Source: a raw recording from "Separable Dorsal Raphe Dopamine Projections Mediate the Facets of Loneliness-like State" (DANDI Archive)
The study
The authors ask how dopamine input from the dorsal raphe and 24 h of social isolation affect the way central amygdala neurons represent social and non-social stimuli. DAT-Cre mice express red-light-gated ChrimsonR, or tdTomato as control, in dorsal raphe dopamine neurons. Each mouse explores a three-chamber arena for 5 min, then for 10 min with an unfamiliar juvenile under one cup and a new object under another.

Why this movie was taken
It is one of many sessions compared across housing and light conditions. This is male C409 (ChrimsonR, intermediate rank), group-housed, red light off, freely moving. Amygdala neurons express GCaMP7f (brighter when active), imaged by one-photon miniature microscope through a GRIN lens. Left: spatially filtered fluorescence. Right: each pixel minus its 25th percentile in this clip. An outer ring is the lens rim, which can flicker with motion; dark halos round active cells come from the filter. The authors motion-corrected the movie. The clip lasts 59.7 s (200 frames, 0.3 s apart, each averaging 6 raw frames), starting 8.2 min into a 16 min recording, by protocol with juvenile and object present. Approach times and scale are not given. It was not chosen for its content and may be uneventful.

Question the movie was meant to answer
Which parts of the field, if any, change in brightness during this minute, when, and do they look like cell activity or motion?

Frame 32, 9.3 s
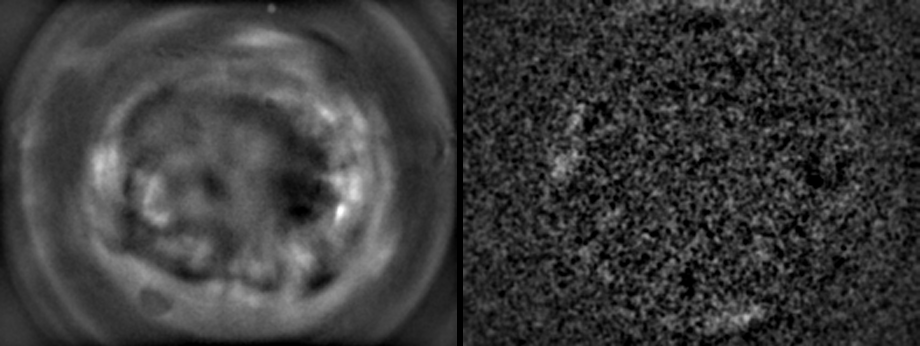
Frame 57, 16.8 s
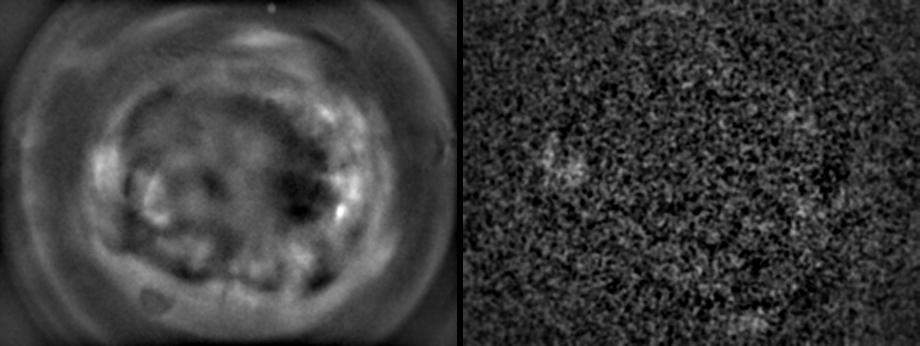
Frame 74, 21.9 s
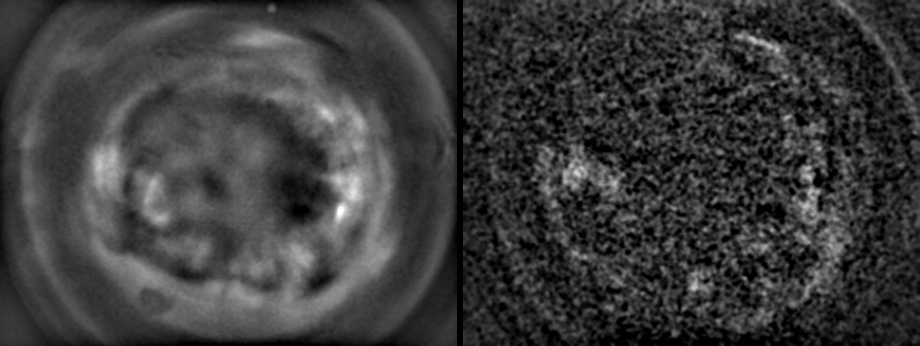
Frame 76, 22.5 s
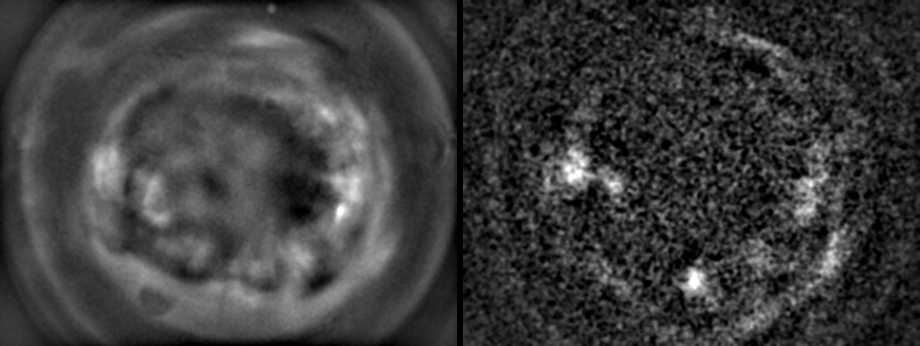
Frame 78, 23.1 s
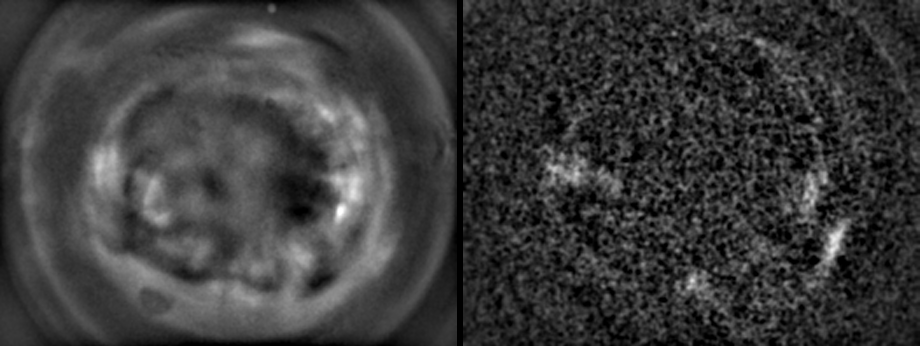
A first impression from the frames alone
A fixed spot switches between bright and below-baseline states faster than GCaMP7f can clear. Seen: the spot is compact and bright at 5.1, 15.3, 22.5, 39.0 and 47.7-49.2 s, but its site is a compact dark hole at 30.6, 35.1 and 57.9 s, and the notes record complete losses within one 0.3 s step (about 6.3, 23.4 and 54.0 s). Known: GCaMP7f rises within a fraction of a second and fades over about a second or longer, so calcium can explain the rises and the slow fades but not the switch-offs. Most of the field often changes little at these steps, so whole-field displacement is also incomplete as an account. Inference: a small bright cell tilting through the focal plane, light gated by a nearby vessel or its blood cells, or real bursts multiplied by such a gate. The steadiest bout (about 47-49 s) may still contain firing.

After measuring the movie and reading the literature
A flickering spot may be blood, not neurons
In a mouse amygdala movie meant to show nerve-cell activity, one spot switches between bright and dark within a third of a second; it sits where small dark lines that look like blood vessels meet, returns in all three sessions of that mouse that were opened, and does not behave like the firing cells seen in other mice, although blood itself was not seen directly.

What could not be tested comes first: no full-rate frames, isosbestic channel or vessel dye were available, so the cause is inferred, and the one test of flow direction came out mixed.

The spot itself is real. It lies on the lower margin of the tissue, is about 17 px across, and fluctuates six times more than same-size discs at the lens centre, while the surrounding ring stays flat. The listed bright and dark frames are as described. Two of the three quoted switch-offs, 6.3 and 54.0 s, are large single steps; the one at 23.4 s ends a three-step fall. 'Below baseline' means only below the clip's 25th percentile.

Is it too fast for GCaMP7f? Eight of eight cell-like spots in two other mice rise and decay over seconds, with positive step skew and largest one-step drops of 7-29% of range. This spot drops by 68% with symmetric steps, and skew is not positive in any of three C409 sessions. Kinetics alone are weaker evidence, since the true floor is unknown.

The place recurs in three of three C409 sessions opened. In two of them it sits where a dark arc and branch, which I read as vessels, meet, and the changing footprint has a tail along the branch; in rec_16122121 the branch is not traced and the site is bright. That session shows one event opposite to a calcium transient: slow brightening, a one-step collapse at 48 s without field motion, recovery over about 8 s. Without it, skew falls from -1.55 to -0.58.

Against blood: measured motion predicts 15-37% of level variance, and 4 of the 17 largest steps coincide with displacement or focus jumps. But 49 of 59 steps above 3.5 units do not, and motion does not predict step size. Tail changes follow the junction by about one frame in two sessions and weakly in the third, but after motion regression the delay holds clearly in one of three, and in main part of it is motion-linked. I therefore do not claim flow.

Blood gating at a small junction remains best at about 65%, motion or focus about 20%, gated firing about 12%. Averaging would blur such switches rather than create them; local registration steps cannot be fully excluded.

The passages read of the source paper mention hand removal of non-neuronal objects but no such spot. The nearest known result is hemodynamic occlusion in cortex (PMC12119086). What remains is one recurrent, cell-sized example in one mouse: chiefly a warning that such a site could be matched across sessions as a neuron.

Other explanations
Motion or tilt moving a bright cell or vessel edge through focus (about 20%). For: cross-validated R2 0.15-0.37 for level; 2 of the 6 largest steps in main and 4 of 17 across sessions coincide with displacement or focus jumps; the lag in main is partly motion-linked. Against: 49 of 59 steps above 3.5 units have no such jump, and motion does not predict steps; overall field change is unrelated to step size, r = -0.05. A focus change confined to this point, or motion lost in 6-frame averaging, cannot be excluded.

Real calcium bursts multiplied by such a gate (about 12%). For: plateaux of seconds (47-49 s) and, in rec_16122123, a peak with slower decline at 46-50 s. Against: nothing in the traces requires it; step skew not positive in 3 of 3 sessions.

Calcium activity alone (about 2%). Against: waveform and drop sizes unlike 8 of 8 presumed cells. Kinetics alone do not decide it: from the lowest floor, 28-39% remains after one step (inference).

Display, decoding or processing artefact (about 1%). Left and right panels agree (r = 0.99), and it repeats in 3 files. Averaging six frames would blur switches rather than create them; the band-pass filter can create halos and sign around a spot but not a localised time course (inference). The authors' non-rigid registration could add local steps; none was measured around the spot, but raw frames are needed.

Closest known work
Nearest: PMC12119086 (opened by keyword), hemodynamic occlusion changing GFP fluorescence in widefield and two-photon imaging of mouse cortex. Same: blood shading mimics activity. Differs: cortex, dilation or oxygenation. Left as new, if blood is the cause: a compact, cell-sized, abruptly switching example recurring at one site in one mouse's amygdala through a GRIN lens.
PMC10495839 (opened by keyword): capillary stalls, most under 8 s. Differs: two-photon stall detection in cortex.
PMC6750893 (opened by keyword): flow fluctuates at capillary bifurcations through alternating red-cell distribution. Differs: cortex and simulation.
PMC9036719 (opened by keyword): miniscope and two-photon imaging of injured cortical vessels; red cells dark against dye. Differs: dye-labelled.
The search was limited; the last query was refused.

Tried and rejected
Heartbeat or breathing: not resolvable at 0.3 s steps; about 60% of power in main is below 0.2 Hz.
Shift, gain and focus regression: partial for level, nil for steps.
Moving bright object: the first local component is one compact footprint; later ones are smaller or reflect vessel edges and motion.
Step asymmetry in main: null; the strong reversal in rec_16122121 is largely one event.
Lag along the tail: tested against circular shifts, random pairs and presumed cells, then against regressed random pairs and time-shifted regressors; it survives in 1 of 3 sessions, so flow is not claimed.
Not possible: raw 20 Hz frames, isosbestic channel, vessel dye.

